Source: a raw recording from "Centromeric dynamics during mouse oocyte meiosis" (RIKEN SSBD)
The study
The collection holds confocal time-lapses of mouse oocytes in meiosis, covering SUMO, the PIAS ligases, Sgo2 and PP2A at centromeres, and centromeric cohesion.

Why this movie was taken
It belongs to a set with tagged SUMO2 or SUMO3 in a conjugatable (gg) or non-conjugatable (ga) form; the ga form, which should not be attachable to other proteins, presumably serves as the comparison. Going by the folder name, this oocyte expresses SUMO3 ga. Green is the tagged SUMO; magenta is not named for this set and is probably H2B-mCherry (chromosomes). It is one of two recordings in the session, probably consecutive parts. Each frame is a maximum projection of 10 confocal planes 2.7 µm apart, so depth is lost. There are 112 frames, about 6.62 min apart, from 0 to 734.3 min; the stage at the first frame is not recorded. Scale 0.085 µm per pixel, field 30 µm. Jumps of the whole field are probably the microscope re-centring. Images are smoothed, gamma 0.8, with one fixed contrast per channel, so a weak channel can show mostly background; bleaching is uncorrected. Three frames are missing and black. Nobody chose this recording for what it shows, so it may be uneventful.

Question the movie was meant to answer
Where is non-conjugatable SUMO3 found relative to the magenta signal, and does either change over the recording?

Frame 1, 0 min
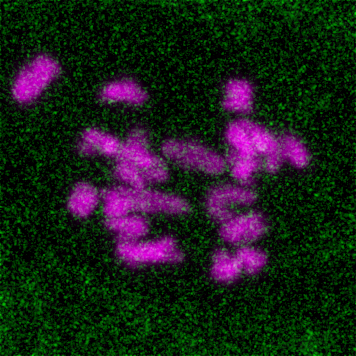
The system is a mouse oocyte in meiosis. Mouse oocytes carry 20 bivalents, each a pair of homologous chromosomes held together by crossovers and arm cohesion. After the nuclear envelope breaks down, a spindle forms without centrioles, the bivalents congress and bi-orient, and separase cuts arm cohesin to part the homologues, while Sgo2–PP2A protects centromeric cohesion for meiosis II. SUMO2/3 normally attaches to targets through its C-terminal diglycine, helped by ligases such as PIAS. The ga form should lack that attachment, so the movie tests where SUMO3 goes when left only with diffusion and non-covalent binding.

The oocyte is probably in prometaphase I. Its chromatin (magenta, probably H2B) is condensed into separate rods, rounded bodies and one bent, open shape, as expected of bivalents seen from different angles. They are scattered over some 20 µm with no plate, and one lies well apart from the rest. Projection overlaps several, so I cannot count all 20.

SUMO3 ga is weak and grainy, with no centromeric spots. Averaged over all the chromatin it is roughly a fifth brighter than just beside it, which could be weak binding or a little leak from the bright chromatin, since the signal is near the detection floor. Around the chromosomes it is sparser than in outer cytoplasm, perhaps because the forming spindle region holds less of it.

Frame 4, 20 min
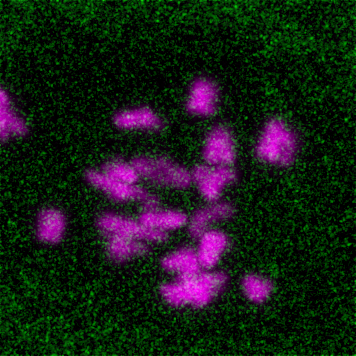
The bivalents are still being shuffled individually, as in prometaphase I, when microtubules and motors push on chromosome arms and kinetochore attachments are mostly provisional. Neighbours change partners within one or two frames. Two rounded bodies that touched at the chromosome mass's edge part by 7 min and end about 5 µm apart, and another on the opposite flank moves outward from about 3 to 5 µm from its neighbours. These are most simply separate bivalents moving apart rather than homologues disjoining, since there is no coordinated two-way split and the others stay scattered without a plate. The bent chromosome opens into a clear C at 7 and 13 min, as a bivalent might when seen side-on, then appears flatter, probably by turning. The lone bivalent is partly out of view, so its return cannot be judged.

SUMO3 ga still forms no distinguishable foci on chromosomes. Its sparser zone persists around them, modestly supporting partial exclusion from the spindle region.

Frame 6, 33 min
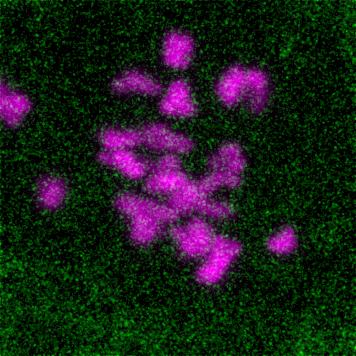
The oocyte is still in prometaphase I. Some bivalents are being drawn apart while others meet near the centre, as expected while kinetochore attachments are still being made and corrected. Two that touched in the inner group part progressively, their centres going from about 3 to 5 to 7 µm apart, while the lower one takes on a curved outline. Nearer the middle, several now overlap in a cross-like cluster, which could be early gathering or only chance overlap in projection. The outlying bivalents stay peripheral, so there is still no plate.

One peripheral body widens from compact to cleft to an inverted U, its lobes still joined at one end. At 13 min two bodies lay side by side here, so this is probably two overlapping bivalents coming apart again, though a single bivalent turning side-on could look the same. With no matching split elsewhere, this is not anaphase.

SUMO3 ga remains diffuse and sparser around the chromosomes, with no foci that follow chromatin through these rearrangements.

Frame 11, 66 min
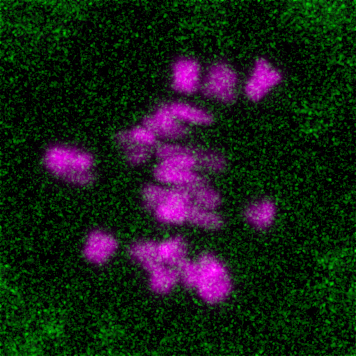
The bivalents are beginning to gather along one line, so prometaphase I has moved from shuffling toward congression. The main group narrows from about 12 to 9 µm but stays about 20 µm long. Two outliers on one flank come closer to it, from about 9 to 6.5 µm and from 7.5 to 5 µm, mostly after 46 min. Some rod-like bivalents now lie across the band, as they might if stretched along a spindle axis perpendicular to it. Mouse oocytes elsewhere form a belt of chromosomes around the early spindle before the plate; this could be such a belt seen edge-on, but that is a guess without a microtubule marker. Bivalents remaining on both flanks rule out a finished plate.

The inverted U resolves into two bodies, about 3.5 µm apart and each roughly bivalent-sized, which supports two overlapping bivalents rather than one.

SUMO3 ga remains diffuse and sparser around the chromosomes, with no distinguishable recruitment as they gather.

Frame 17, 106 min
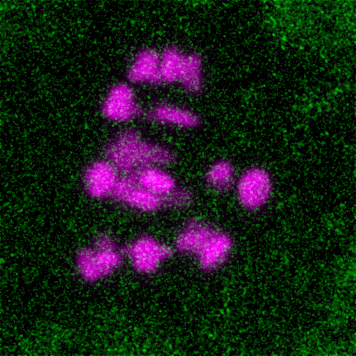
The bivalents are still congressing, but reversibly, so this remains prometaphase I. The two outliers on one flank join the band: the lower is in contact by 73 min, and the other closes on it between 86 and 99 min, its centre ending about 4 µm from the band's midline instead of 9.

On the opposite flank, the small outlier comes in by 79 min. It then appears to meet a larger bivalent leaving the band, and by 93 min the pair lies further out. They part to about 3 µm by 106 min; their unequal sizes suggest two bivalents rather than separating homologues. The lower chromosomes also spread from about 8 to 13 µm across after 86 min, so the gathering I described is not a steady advance. Probably, kinetochore attachments are still being released and remade. One slender bivalent stays aligned across the band from 73 min, perhaps held under tension from both poles.

SUMO3 ga remains diffuse, with no foci. Its average over the chromatin is still about a tenth above the immediate surroundings, roughly half the excess seen at the start, so no recruitment accompanies congression.

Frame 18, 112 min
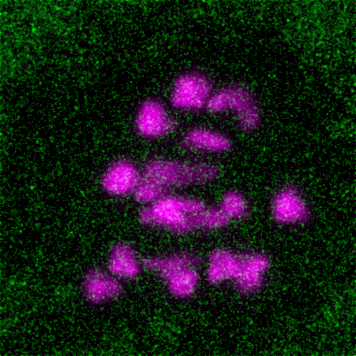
The smaller of the two outlying bodies has returned to the main group while the larger stayed out, so congression continues one chromosome at a time in prometaphase I. Discounting a shared shift of about 3 µm, the small body moves inward by about 2 µm and now touches or overlaps the end of an elongated bivalent. Its distance from the larger one grows from about 3 to nearly 5 µm. Their independent movement supports two separate bivalents, probably at different stages of attachment.

Several mid-group bivalents now lie elongated and nearly parallel across the band, as expected if more are being pulled toward opposite poles, though turning and overlap in projection could contribute. At one end, a curved bivalent stands clear of its neighbour; at the other, a clump opens into two bodies about 3 µm apart, so there is still no plate.

SUMO3 ga shows no chromosome-linked foci. Its sparser zone shifts with the chromosomes, making a fixed illumination pattern less likely.

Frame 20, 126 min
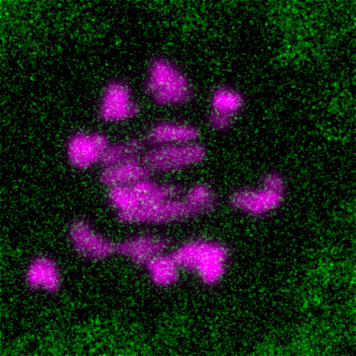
Congression is still incomplete in prometaphase I: the middle bivalents hold their alignment across the band while those at its ends spread out again. After allowing for a shared drift of roughly 3 µm, one bivalent at the lower end moves about 2 µm outward, and its distance from its neighbour grows from about 3 to 5 µm. That neighbour lengthens into a curved rod. In the opposite end group, two neighbours also move apart, from about 4 to 5 µm, as the arched one becomes compact, probably by turning end-on. These unequal movements suit attachments that are still being remade, rather than a coordinated anaphase.

The remaining side outlier changes from compact to L-shaped by 119 min, then extends one end toward the band without its centre clearly approaching. It has probably rotated, perhaps pulled by one kinetochore, but it has not congressed.

SUMO3 ga stays diffuse and sparser around the chromosomes, with no recruitment as bivalents turn or stretch.

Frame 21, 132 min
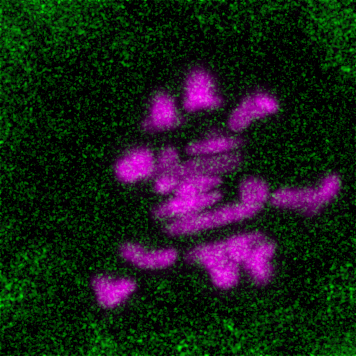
The chromosome array turns slightly as a unit while several bivalents continue to adjust individually. Beyond a common drift of about 4 µm, the bivalents at one end lag while those at the other move ahead, and the rods across the middle tilt in the same sense, a turn of roughly 5–10°. This suggests the bivalents now share a mechanical framework, probably the forming spindle, although rotation of the whole oocyte would look similar.

The side outlier straightens from an L toward a rod about 6 µm long. Its inner end nearly touches the band, where a long rod ends in a hook that may be a second, overlapping bivalent. Their centres approach only slightly, so the outlier is mainly reaching inward and has not congressed. A compact bivalent at the upper end also opens into a rod, by turning or being stretched. The lower outlier comes slightly closer to its neighbour, from about 5 to 4 µm. Prometaphase I continues, without a plate.

SUMO3 ga remains diffuse, with no chromosome-linked foci.

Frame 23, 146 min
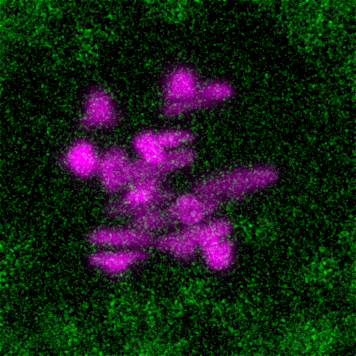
The last clear outliers are being drawn into the array in prometaphase I. The lower one first slips away from its neighbour, from about 4 to nearly 6 µm by 139 min, then closes to about 2 µm, and the two end nearly parallel across the band. This could be late capture by the second pole, with the bivalent coming under tension. The side outlier straightens into a rod of about 7 µm by 139 min, then its inner end overlaps the band, as if one kinetochore leads it in.

The upper end is less settled: two neighbours part from about 3.5 to 7 µm, and one of them comes to overlap the rod on its other side. With such exchanges there is still no plate. The long middle rods also blur into fainter chromatin, probably by turning or changing depth.

The hook at the end of one long rod separates from it as a rounded body at 139 min, so these are two bivalents.

SUMO3 ga remains diffuse and sparser around the chromosomes.

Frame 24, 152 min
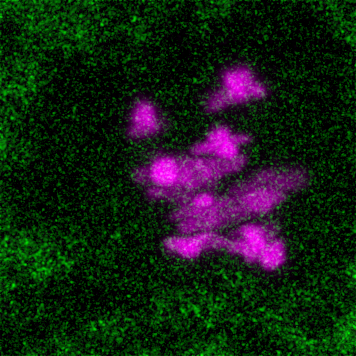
The bivalents on both flanks move in toward the array, so congression gains ground in late prometaphase I. Beyond a shared drift of about 5 µm, the bright compact bivalent at one edge moves roughly 2 µm inward and now overlaps the fainter chromatin of the band. On the opposite flank, the outer end of the side outlier also draws in by about 2 µm, continuing the inner-end-first entry seen at 146 min, perhaps by motor-driven sliding along spindle fibres. The array's greatest width falls from about 18 to 15 µm.

Not all bivalents follow: the compact one at the upper corner lags behind, and its gap from the upper end group grows from about 7 to 8.5 µm. With that group still detached, there is no plate. The two parallel rods at the lower end no longer resolve separately, probably because they now overlap.

SUMO3 ga remains diffuse, without chromosome-linked foci, and its sparser zone again travels with the chromosomes.

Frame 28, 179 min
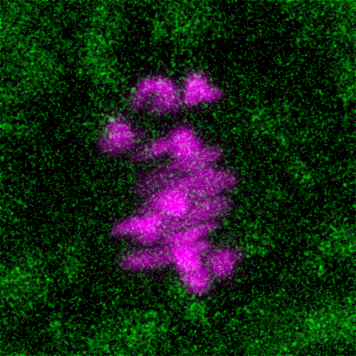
Congression moves ahead: most bivalents are now stacked in a narrower belt of nearly parallel rods, as in late prometaphase I. The main group narrows from about 14 to 10 µm, almost all by 172 min, as rods jutting from opposite flanks come into register. Bivalents pulled toward both poles would probably balance near the spindle middle like this, with cohesion and crossovers resisting the pull. There is no microtubule marker to confirm it, and overlap makes rods hard to separate.

The upper bivalents remain outside the belt. Two that overlapped at 152 min part to about 3.5 µm by 172 min, and one then opens into an arch, probably by turning side-on. The compact corner bivalent nears the arched one, from about 8 to 5 µm, but gains only about 1 µm on the belt, so attachment there is still being worked out and no plate is complete.

SUMO3 ga stays diffuse and sparser around the belt. A few grains over the upper bivalents at 179 min are no more than background noise.

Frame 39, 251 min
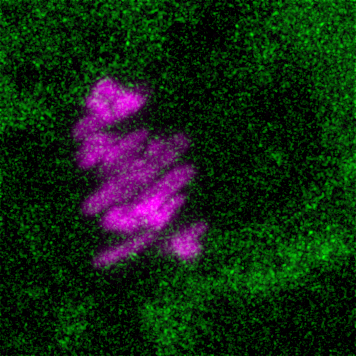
The upper bivalents are finally incorporated into the belt, so nearly all bivalents now share one array in late prometaphase I. By 192 min two compact bodies connect with the belt's upper end. By 212 min they and their neighbours form a chain, and by 238 min the last separate one has merged into that cluster. The slow, piecemeal entry suggests each bivalent had to obtain its own bipolar attachment, though overlap in projection could exaggerate the joining.

The rods become more clearly parallel and tilt by roughly 25° while the belt's long axis turns about 15° in the same sense, supporting a shared spindle framework, although rotation of the whole oocyte could add to this. Many rods are 6–9 µm long, probably bivalents stretched between poles while cohesion holds the homologues together. One compact body, which looked elongated or two-lobed at 218–238 min, remains beside the lower end, so alignment is incomplete.

SUMO3 ga is no brighter on the chromosomes than just beside them, beyond noise; the faint early excess has mostly faded. By 251 min its sparser zone extends well beyond the belt along the rods' direction, consistent with exclusion from the spindle.

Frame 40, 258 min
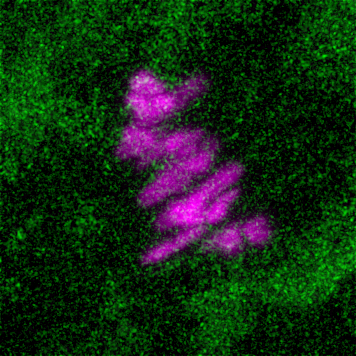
The bivalents keep lining up in the belt, with further ones probably being pulled lengthwise between the poles, so the oocyte remains in late prometaphase I with an incomplete belt. Beyond a shared drift of roughly 4 µm, the compact body beside the lower end opens into two lobes about 2.5 µm apart, set nearly along the rods' direction. It could be bi-orienting, with its two homologues stretched apart but still linked, though turning side-on or a second overlapping bivalent could look the same; a similar two-lobed shape had come and gone at 218–238 min. It has not moved into the belt, and the other rods have not split, so this is not anaphase.

At the upper end, a fainter rod of about 3 µm now projects from the cluster, roughly parallel to the rest. In the lower belt, a dense block resolves into a long and a short parallel rod, by rotation or better alignment.

SUMO3 ga remains diffuse, without foci on these bivalents, and its sparser zone moves with the array.

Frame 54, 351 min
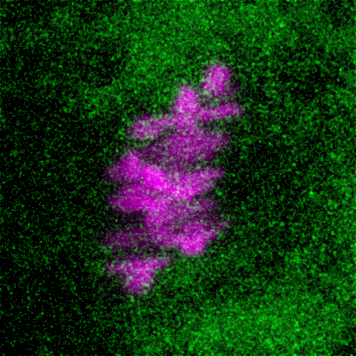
The bivalents turn together while congression first loses ground and then recovers, so the oocyte is still in late prometaphase I. The belt's long axis swings by roughly 45° and its rods by about 20° in the same sense, so the array probably turns with its spindle while also becoming oblique to it.

The two-lobed bivalent beside the lower end joins the neighbouring rods by about 271 min, supporting its gain of bipolar attachment. By 291 min, however, three compact bodies stand clear on both flanks, one about 6–8 µm from the belt's middle. They have rejoined or overlap the array by 351 min, perhaps after attachments were released and remade; rotation could also have exposed bivalents hidden by projection. One compact body still protrudes from the upper end, and there is no coordinated split.

The cytoplasmic SUMO3 ga signal rises by roughly a quarter to a half over this interval, probably as more protein is made or as the array lies shallower. Its sparser zone turns with the rods, strengthening the case for spindle exclusion. A few grains over chromatin at 337 min do not persist.

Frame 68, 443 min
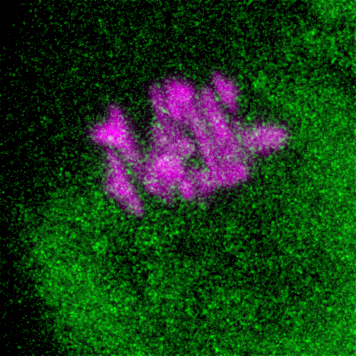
The whole chromosome array turns far while its bivalents stay under bipolar-looking tension, so the oocyte remains in late prometaphase I. The parallel rods swing by roughly 70° and the belt by nearly 60° in the same sense, mostly after 397 min, probably as the spindle turns or the whole oocyte rolls. The belt also shortens steadily, from about 21 to 18 µm by 410 min and to 16 µm by 443 min, and rods pack closely by 430 min.

That order is partly lost by 443 min: a pair at one end stands apart, and a gap of about 1.5 µm opens within the belt. Attachments may be changing again, or the tilt may separate bivalents that overlapped. The upper outlier lengthens at 384 min, then stands clear at 404–437 min, still unaligned, before touching the belt again. No coordinated split appears, so there is no anaphase.

SUMO3 ga's richer cytoplasm on either side of the belt turns with it, which fits spindle exclusion but equally a rolling oocyte. No persistent foci form on chromosomes.

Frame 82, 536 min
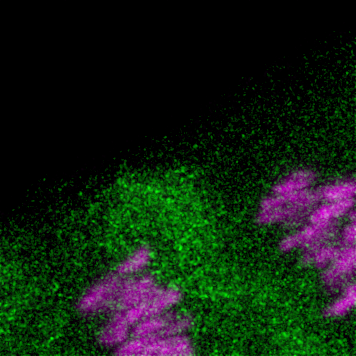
The oocyte has entered anaphase I: its homologues begin to part between 523 and 530 min and are fully apart by 536 min. At 530 min the array has widened along the rods from about 11 to 15 µm, its long rods are replaced by shorter ones in offset rows, and a dark gap opens between them at one end. By 536 min two chromosome masses face each other along that axis, with roughly 9 µm between their near edges. That coordinated split, absent until now, suggests APC/C activation freed separase to cut arm cohesin; spindle forces would then pull the homologues apart, and elongation probably widened the gap. Sgo2–PP2A should still protect centromeric cohesion, but sister chromatids are not resolved here. Both masses are partly out of view, so complete segregation cannot be judged, although no chromosome lags in the visible gap.

Before this, the bivalents had packed into a compact, metaphase-like array as it turned by a further 80–90°. The outlier at one end touched it by 490 min, but single bodies still protruded from both ends at 523 min.

SUMO3 ga shows no distinguishable foci on the separating chromosomes. It occupies the space between the masses, so exclusion from the midzone is not evident, though cytoplasm above or below could contribute.

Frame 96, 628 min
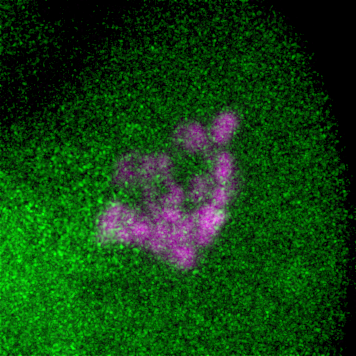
The oocyte has completed most homologue segregation, is dividing its cytoplasm and is probably moving from telophase I toward meiosis II. The two sets still move apart at 549 min, their gap growing from about 9 to 15 µm, which confirms anaphase I. The cell outline is indented between them at 549–556 min, and a separate compartment lies beyond a dark cleft by 576–602 min. This is probably the cleavage furrow and then the first polar body, although no chromatin is yet visible in that compartment.

Only one set is in view from 563 min. Its dyads first fuse into a compact mass, then a crescent by about 600 min, and after that loosen into an open ring with separate bodies, about 13 µm across at 628 min. Between the two divisions, mouse oocytes normally keep their chromosomes condensed and rebuild a spindle, so this looks like early prometaphase II. Turning could also expose the hollow. The cell edge about 9 µm away curves gently, so this is probably the oocyte's retained set.

SUMO3 ga dims around the mass from 563 to about 596 min, then recovers. The chromatin dims and recovers over the same period, so a change of depth is the simplest explanation. SUMO3 ga does not coat the condensed set. In a companion oocyte, SUMO2 gg on the retained chromatin reached nearly twice its surroundings at this stage.

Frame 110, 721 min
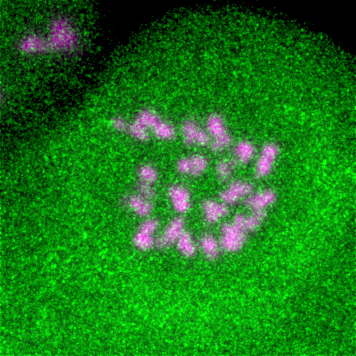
The oocyte has reached meiosis II and is organising its retained dyads into what is probably a metaphase II-like plate viewed along the spindle axis. The tangled ring opens between 642 and 688 min into roughly 20 compact bodies, close to the 20 dyads expected. From 688 min most keep their neighbours and spread evenly over some 12–14 µm. Without depth or a microtubule marker, full alignment cannot be confirmed.

A smaller compartment with its own chromatin, separated by a dark cleft, is in view from 662 min. It is probably the first polar body, which supports my reading that the oocyte's retained set was being followed. A thin, faint chromatin tail some 6–7 µm long at the array's near edge points toward it from 688 min and stays out until 715 min. Its tip then draws in by about 3.5 µm within one frame, as if a stretched dyad were released from one attachment or captured late.

The SUMO3 ga overlap at 628 min does not persist as foci, so binding is unsupported. Its cytoplasmic signal rises steeply as the dyads spread. SUMO3 ga is about 14% dimmer in the gaps of the array than in surrounding cytoplasm, consistent with spindle exclusion, and dimmer in the polar body, perhaps because it is thinner.

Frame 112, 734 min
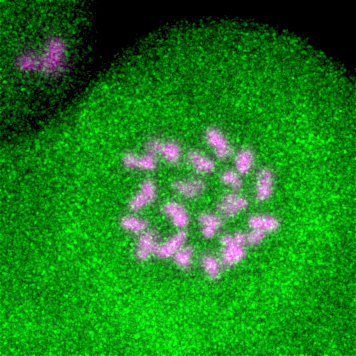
The oocyte is tidying its dyads into a rounder array, probably as late congression finishes in meiosis II. After allowing for a shared drift of about 1.5 µm, the dyads nearest the polar body move inward by about 1.5–2 µm, mostly by 728 min. The chromatin tail joins the array's edge, supporting late capture of a dyad. Inside, one dyad fades while a fainter neighbour brightens, probably through small depth changes as kinetochore forces move or turn them.

Roughly 20 bodies remain, and their paired lobes do not part in concert. Sister cohesion is therefore probably intact, as expected if centromeric cohesin was protected through meiosis I. Mouse eggs normally arrest at metaphase II, but the recording ends too soon to show an arrest.

SUMO3 ga again forms no lasting chromosomal foci and stays sparser within the array. Across both divisions it remained mainly cytoplasmic, its local thinning shifting with chromosomes and probably the spindle. That fits little stable chromosome binding without conjugation, though weak binding could be hidden by noise.

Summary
The oocyte completes meiosis I and rebuilds a chromosome array for meiosis II. Crossovers and arm cohesion hold homologues together while kinetochores gain attachments to opposite poles. From 0 min, scattered bivalents shuffle individually, as in prometaphase I. They gather into a belt between about 66 and 251 min, but some leave and return, probably as attachments are released and remade. From about 258 to 523 min the array turns repeatedly and compacts. Homologues begin to part between 523 and 530 min, the first coordinated split, implying separase activity and loss of arm cohesion, and the sets continue apart at 549 min. The cell outline indents between them at 549–556 min and a separate compartment lies beyond a cleft by about 600 min; its chromatin, visible from 662 min, makes it probably the first polar body. The retained set compacts, then loosens by 628 min, probably entering prometaphase II. From 688 min roughly 20 bodies, probably dyads, spread into a round, plate-like array, and a stretched chromatin tail draws in after 715 min. Sisters show no coordinated parting by 734 min. Without microtubule or centromere markers, spindle behaviour and centromeric protection are inferred.

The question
Mostly answered. SUMO3 ga is mainly diffuse in the cytoplasm and sparser around the chromosomes (0, 112, 152 min), and no centromere-like foci form through either stage of meiosis. On average it is about 18% brighter over bivalents than beside them at 0–46 min and about 10% at 53–152 min; the excess then fades into the noise and stays within a few per cent. The sparse zone moves with the array (258, 351 min), and gaps in the meiosis II array are about 14% dimmer than surrounding cytoplasm (715–734 min). Chromatin changes from bivalents to separated sets, then dyads. The cytoplasmic signal rises almost fivefold, and similarly in a second SUMO3 ga oocyte, which favours continued translation, though depth adds to it. In two companion SUMO2 gg oocytes the chromosomes do stand out, reaching about twice their surroundings, in one on the metaphase I rods and in the other on the telophase set. So the chromosome coat probably needs conjugation, although SUMO2 and SUMO3 differ and projection could hide weak binding.

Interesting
1. SUMO3 ga thins around chromosomes in both meioses, and at 251 min the zone extends along the rods' direction. The spindle region may exclude it or simply hold less cytosol. Thinning is fairly certain, its cause is not. Compare free fluorescent protein and a tubulin marker, with and without nocodazole.

2. The faint early excess over bivalents fades by about 280 min while H2B stays equally bright, which argues against a constant leak from the chromatin channel. A second SUMO3 ga oocyte starts at only about 9%. It could be weak non-covalent binding left from the nucleus, or a distortion near the detection floor. Confidence is low; unlabelled chromatin, FRAP and a SIM-interaction mutant of SUMO3 ga would test it.

3. Single bodies still protrude from the array at 523 min, within 7 min of the first visible parting. Anaphase may begin before full alignment, or these bivalents may be attached but displaced in projection. Confidence is low to moderate; track kinetochores in 3D with a Mad2 and a securin reporter.

